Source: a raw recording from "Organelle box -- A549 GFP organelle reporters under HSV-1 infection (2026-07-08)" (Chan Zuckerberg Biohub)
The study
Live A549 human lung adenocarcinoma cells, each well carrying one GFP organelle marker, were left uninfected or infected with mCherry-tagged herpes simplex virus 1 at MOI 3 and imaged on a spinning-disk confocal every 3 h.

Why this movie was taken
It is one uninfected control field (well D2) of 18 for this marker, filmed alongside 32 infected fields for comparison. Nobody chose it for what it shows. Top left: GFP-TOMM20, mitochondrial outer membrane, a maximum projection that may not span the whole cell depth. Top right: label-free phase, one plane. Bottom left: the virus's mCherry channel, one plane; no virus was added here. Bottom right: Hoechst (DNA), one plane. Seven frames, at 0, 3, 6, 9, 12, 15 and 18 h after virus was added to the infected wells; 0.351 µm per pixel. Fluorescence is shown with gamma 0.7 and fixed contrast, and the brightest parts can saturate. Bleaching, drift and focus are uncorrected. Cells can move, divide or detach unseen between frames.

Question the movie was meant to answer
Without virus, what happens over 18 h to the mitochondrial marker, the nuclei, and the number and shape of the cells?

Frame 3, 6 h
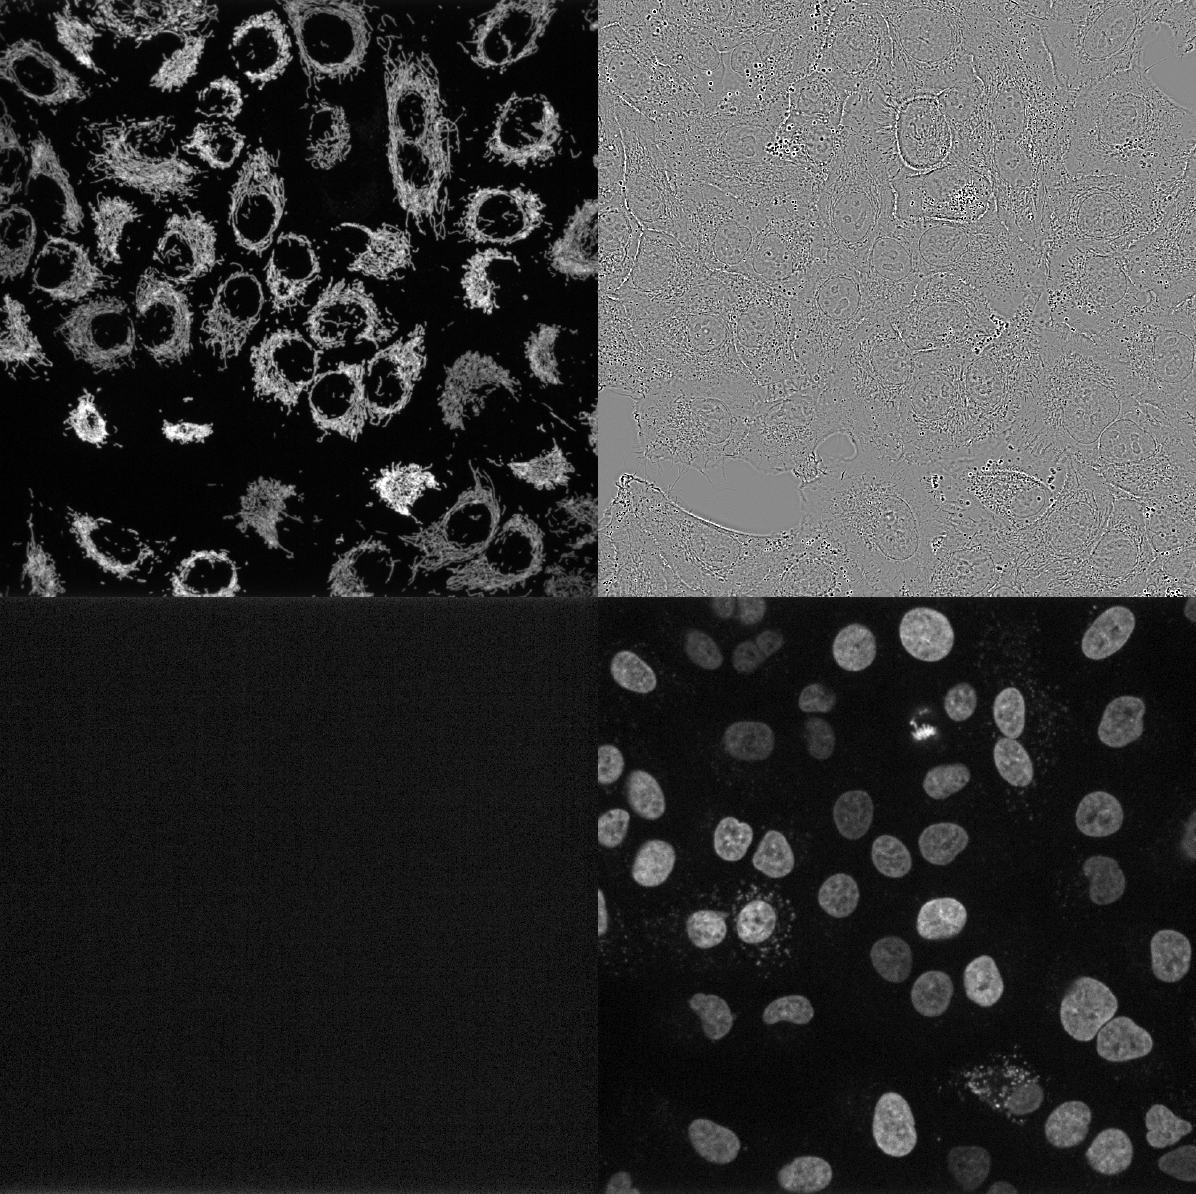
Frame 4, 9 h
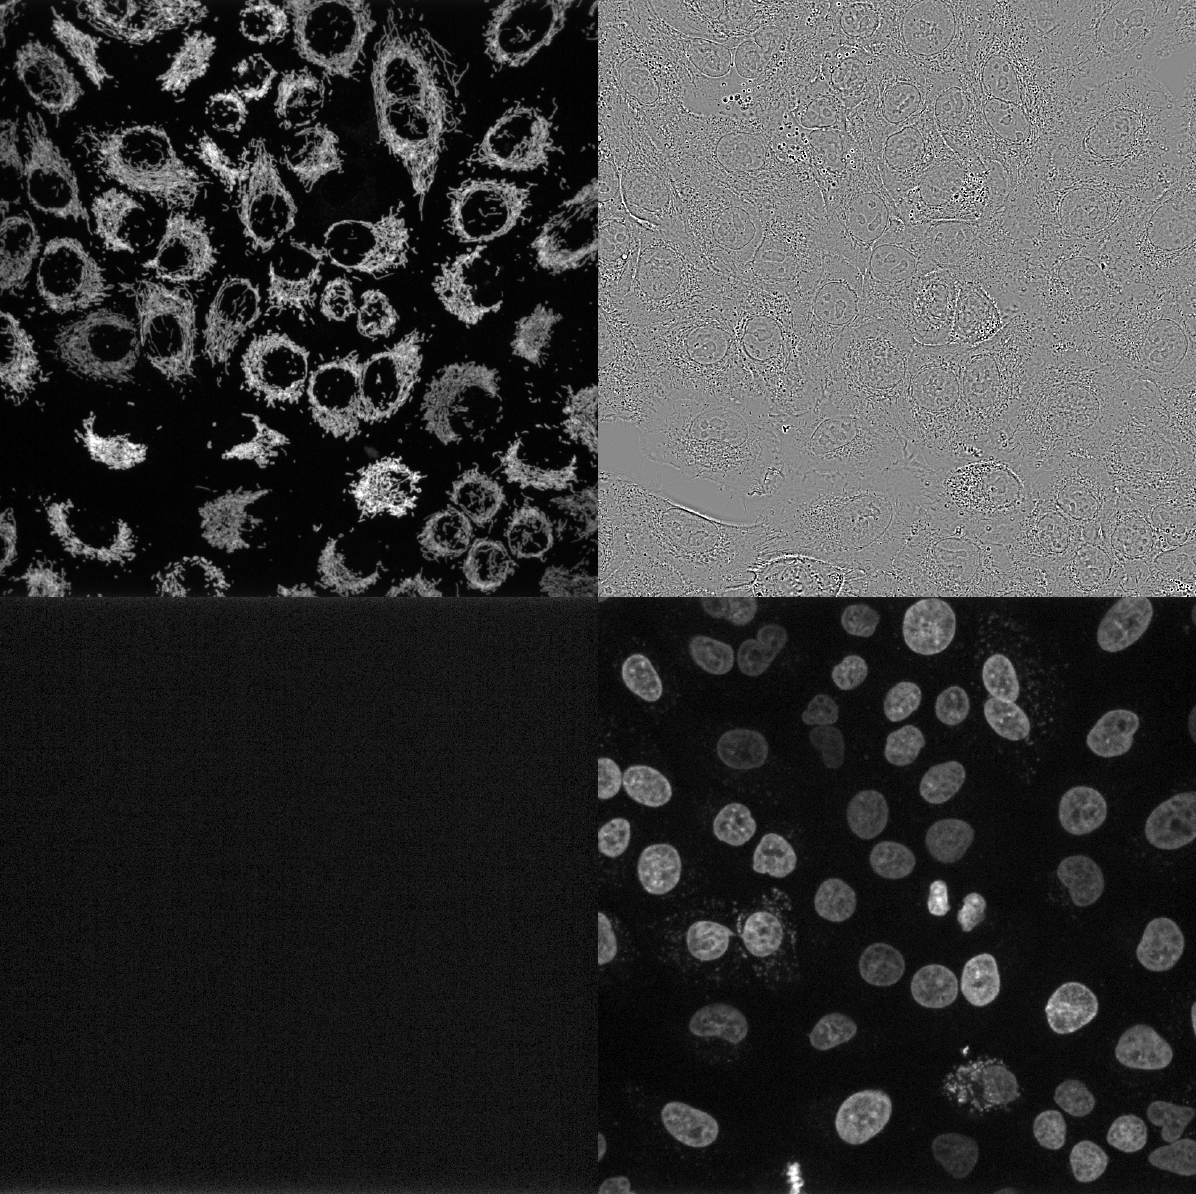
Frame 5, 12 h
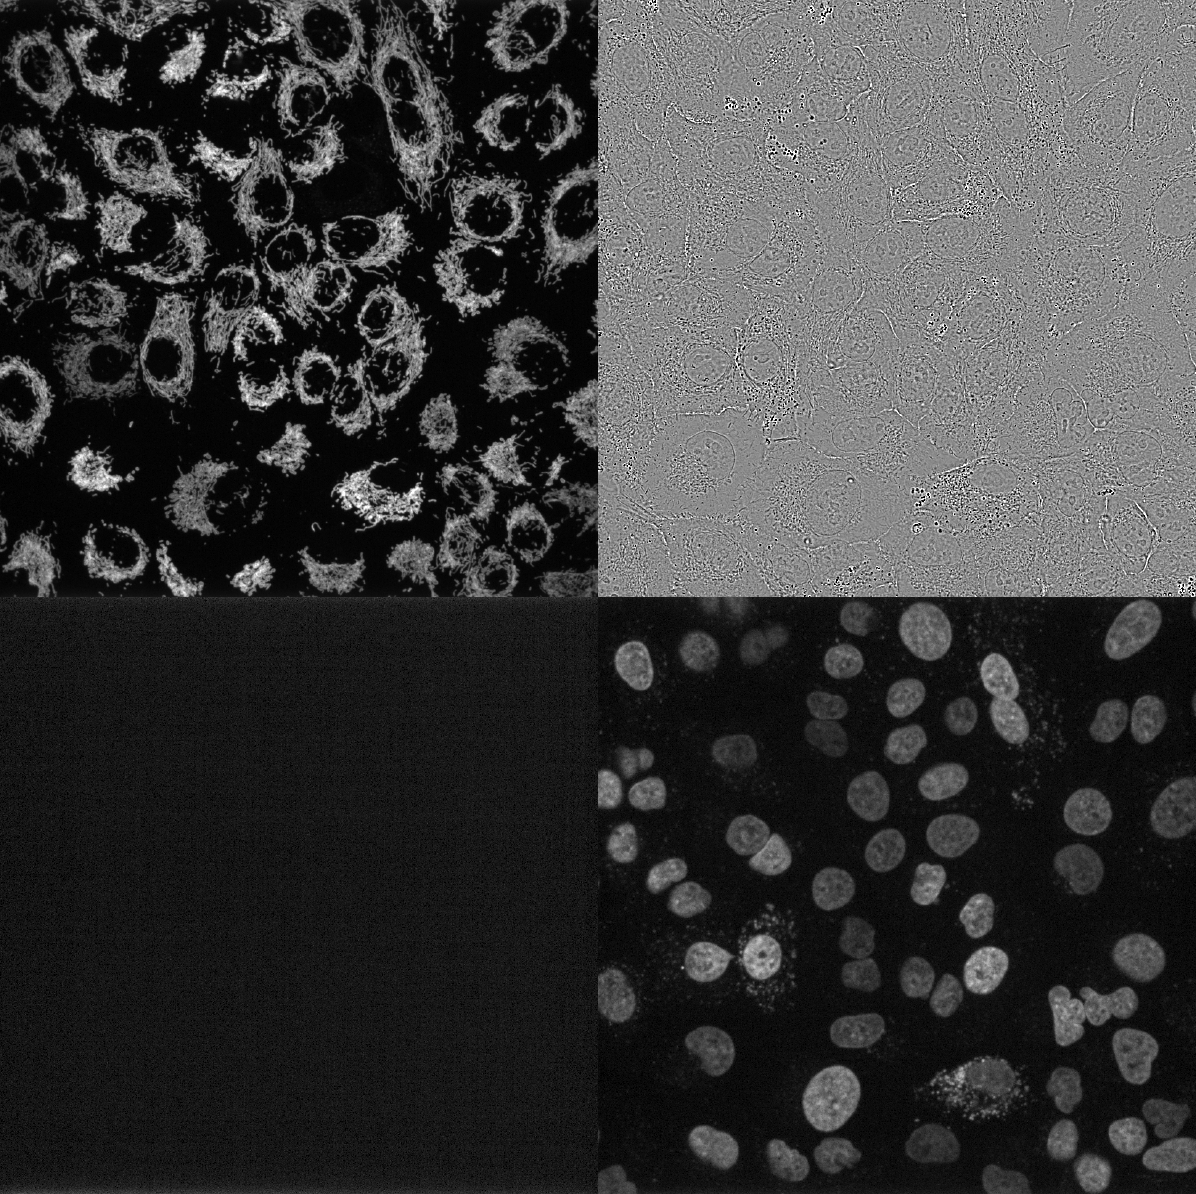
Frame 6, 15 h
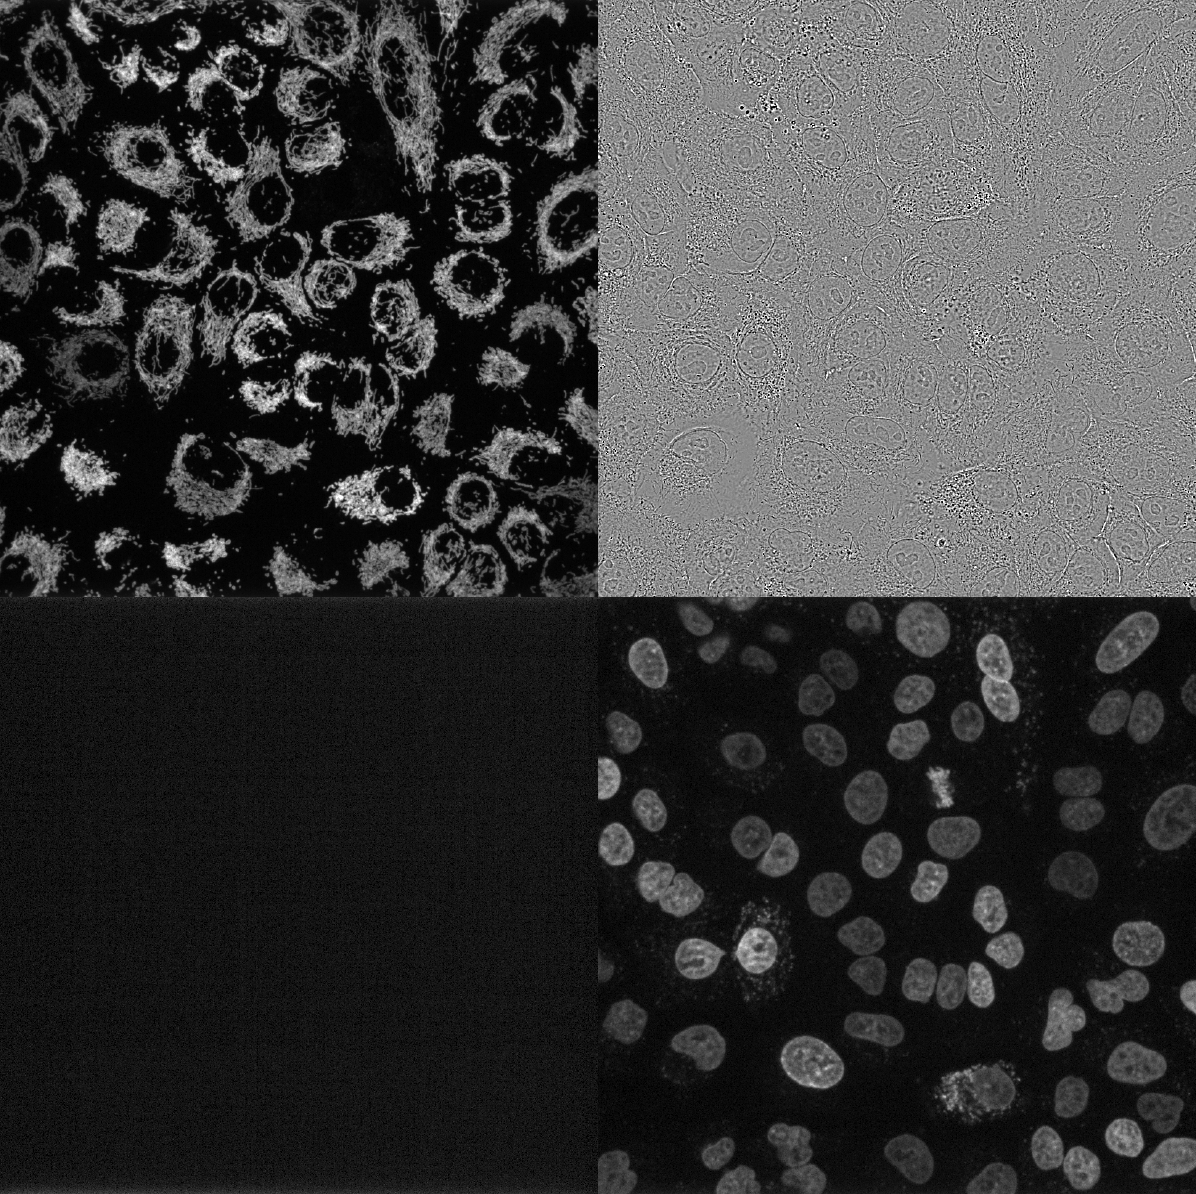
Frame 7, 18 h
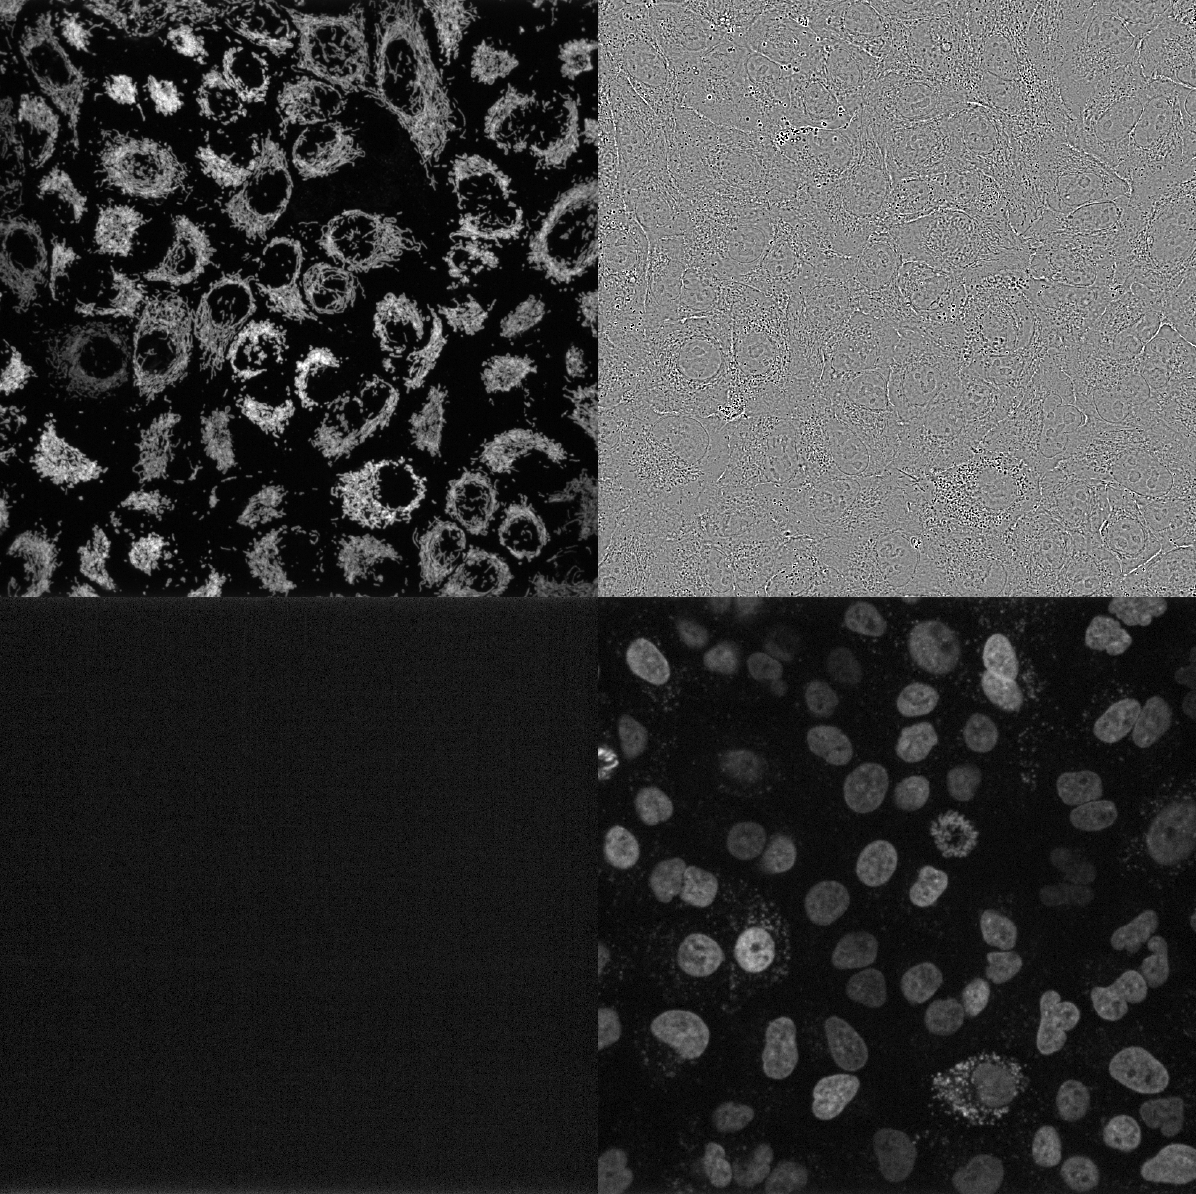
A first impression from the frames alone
One of two probable sister cells progressively loses GFP-TOMM20 and its network turns hazy, while the other stays bright. Frames: at 0-6 h both cells of the pair have readable mitochondrial threads. From 9 h the left cell is clearly dimmer than its neighbours, and by 15-18 h it is a faint, poorly resolved haze around a dark nuclear area, while the adjacent sister keeps a bright threadlike network. By position, the dimming cell appears to be the one whose nucleus tapered toward its sister at 9-15 h. Neither cell visibly divides in this window, so dilution by division does not explain the loss. Bleaching should affect both sisters similarly. Inference: reporter silencing, selective loss of outer-membrane protein or mitochondria (mitophagy), a change in cell height or focus, or a result of abnormal chromosome partition at their birth that removed or damaged the transgene locus. The notes describe the nucleus but not this mitochondrial divergence.

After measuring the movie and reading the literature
One of two paired cells loses mitochondrial tag
In one pair of neighbouring cells that look like newborn sisters, one cell steadily loses about 60% of its fluorescent mitochondrial tag over 15-18 hours while the other gains signal; the fading cell's mitochondria keep their shape, which suggests, but does not prove, that it stopped making the tag.

This concerns one pair of cells in one of four control movies. The tests that would settle the cause (GFP mRNA, DNA FISH, a second mitochondrial marker, the z-stack) cannot be run on these files.

What is seen: two small, bright, touching nuclei at 0 h grow by about 70% in area without dividing, as newborn sisters would, although the birth was not filmed. The cells start with similar GFP-TOMM20 and then part. The left cell's mean falls 732 to 269 and its integral 1.89 to 0.75 million; the right cell's integral rises 1.44 to 2.49 million. This does not depend on the pixel threshold. Among 43 GFP-positive tracks the left cell has the strongest fall in mean, 0.37 against a next lowest 0.57 and median 0.77. Against its uniqueness, 4 of 43 tracks lose more integrated GFP, but they lose GFP-positive area as well, whereas the left cell keeps its area (1.03); and 6 of 43 fall at every step. Bleaching, about 0.77 in this movie, is not enough.

The reader's haze is not supported: rescaled, the threads are resolved in every frame and relative texture is nearly constant. Divergence is clear by 6 h, earlier than reported. Could the processing have made it? The projection may miss depth, and no stack is available, but sharp threads, stable area and a seven-frame trend beside a rising sister make that unlikely (about 5%).

What is inferred: from 3 h the loss fits one exponential with half-life about 11-12 h, or 14-16 h after bleaching correction, as stopped synthesis of a slowly degraded protein would give. Faster TOMM20 turnover would look the same. GFP-negative cells exist in 3 of 4 control movies, and the one followed by eye through division here gave two negative nuclei. Reporter loss or silencing is thus the likeliest reading, about 70%, yet no cell was seen to go from positive to negative.

The nucleus of the fading cell is pointed towards its sister. A Hoechst link is stronger than in any other close pair at 6 and 9 h, second of 24 at 12 h, and ordinary at 15 and 18 h. A chromatin bridge that disabled the reporter locus would join both facts, but coincidence is more likely on present evidence, specks may add to the link, and the lower Hoechst is within pair scatter.

The record has no paper. Nearest opened work is delayed EGFP fading after loss of an artificial chromosome (PMC3671967); bridges and micronuclei suppressing transcription come next (PMC10322708). New here is only the filmed pair. In these control fields, dim or GFP-negative cells occur without virus, so such cells in infected fields need not be infection damage.

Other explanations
- Faster turnover of TOMM20 or its tag alone (about 12%). Network would stay intact, exponential loss too; cannot be separated from stopped synthesis here.
- Selective mitophagy or mitochondrial loss (about 10%). Against: GFP-positive area ratio 1.03 and intact threads, no bright GFP debris. Not excluded without a second marker.
- Focus, cell height or a projection that misses part of the cell (about 5%). For: the archive's projection may not span the whole depth, and no stack is available. Against: constant texture, sharp threads, seven-frame trend, stable area from 6 h.
- Bleaching alone (under 2%). Against: cohort 0.77, sister 0.77, left 0.37.
- Dilution by division or spreading (under 2%). Against: no division seen; integral falls 62% from 3 to 18 h at kept area.
- Cell swap (under 2%). Against: continuous position, outline and nucleus.

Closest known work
- PMC3671967 (opened at passages), nearest: EGFP on a human artificial chromosome; cells that lose it become non-fluorescent only after a delay because EGFP persists. Same: reporter loss followed by run-down of existing protein. Differs: population flow cytometry over days, an artificial chromosome, no sister movie. Left as new: one filmed pair diverging on intact mitochondria, with cause unproven.
- PMC10322708 (opened at passages): micronuclei and chromosome bridges as sources of heritable transcriptional suppression. Same: a nuclear aberration at division can lower expression. Differs: measured there on identified chromosomes; here locus, bridge and transcription are unverified.
- PMC4924756, PMC9806258 (search abstracts only): artificial-chromosome GFP gain and loss assays.
- PMC7652394 (abstract only): a defined sister-chromatid fusion visualised in human cells.
- PMC12528419 (abstract only): daughter nuclei joined by chromatin bridges are under tension, which would fit a pointed nucleus.

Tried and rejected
- Haze as network breakdown or defocus: not supported by rescaled views or texture.
- Lowest integrated loss in the cohort: rejected; 4 of 43 tracks are lower.
- Monotonic fall as distinctive: rejected; 6 of 43 fall at every step.
- Bridge persisting to 15-18 h: not supported; link is ordinary among close pairs then.
- Hoechst deficit as proof of unequal DNA: rejected; other young pairs vary as much or more.
- Faint cell in field_A_2_2 as a later stage: ring signal 72 to 35 before background subtraction, no clear threads; may be autofluorescence.
- Second dim cell at the left edge of the main movie (18 h, mean 240): edge-clipped, not testable.
- Dim cell in field_D_2_8 near (300-350, 360-380): already dim at 0 h, stable by eye.
- Other divergent pairs: the proximity finder returned 31 entries, many the same pair at several start times; the other large changes are edge-clipped or sign-reversing, and sisterhood is unverified.

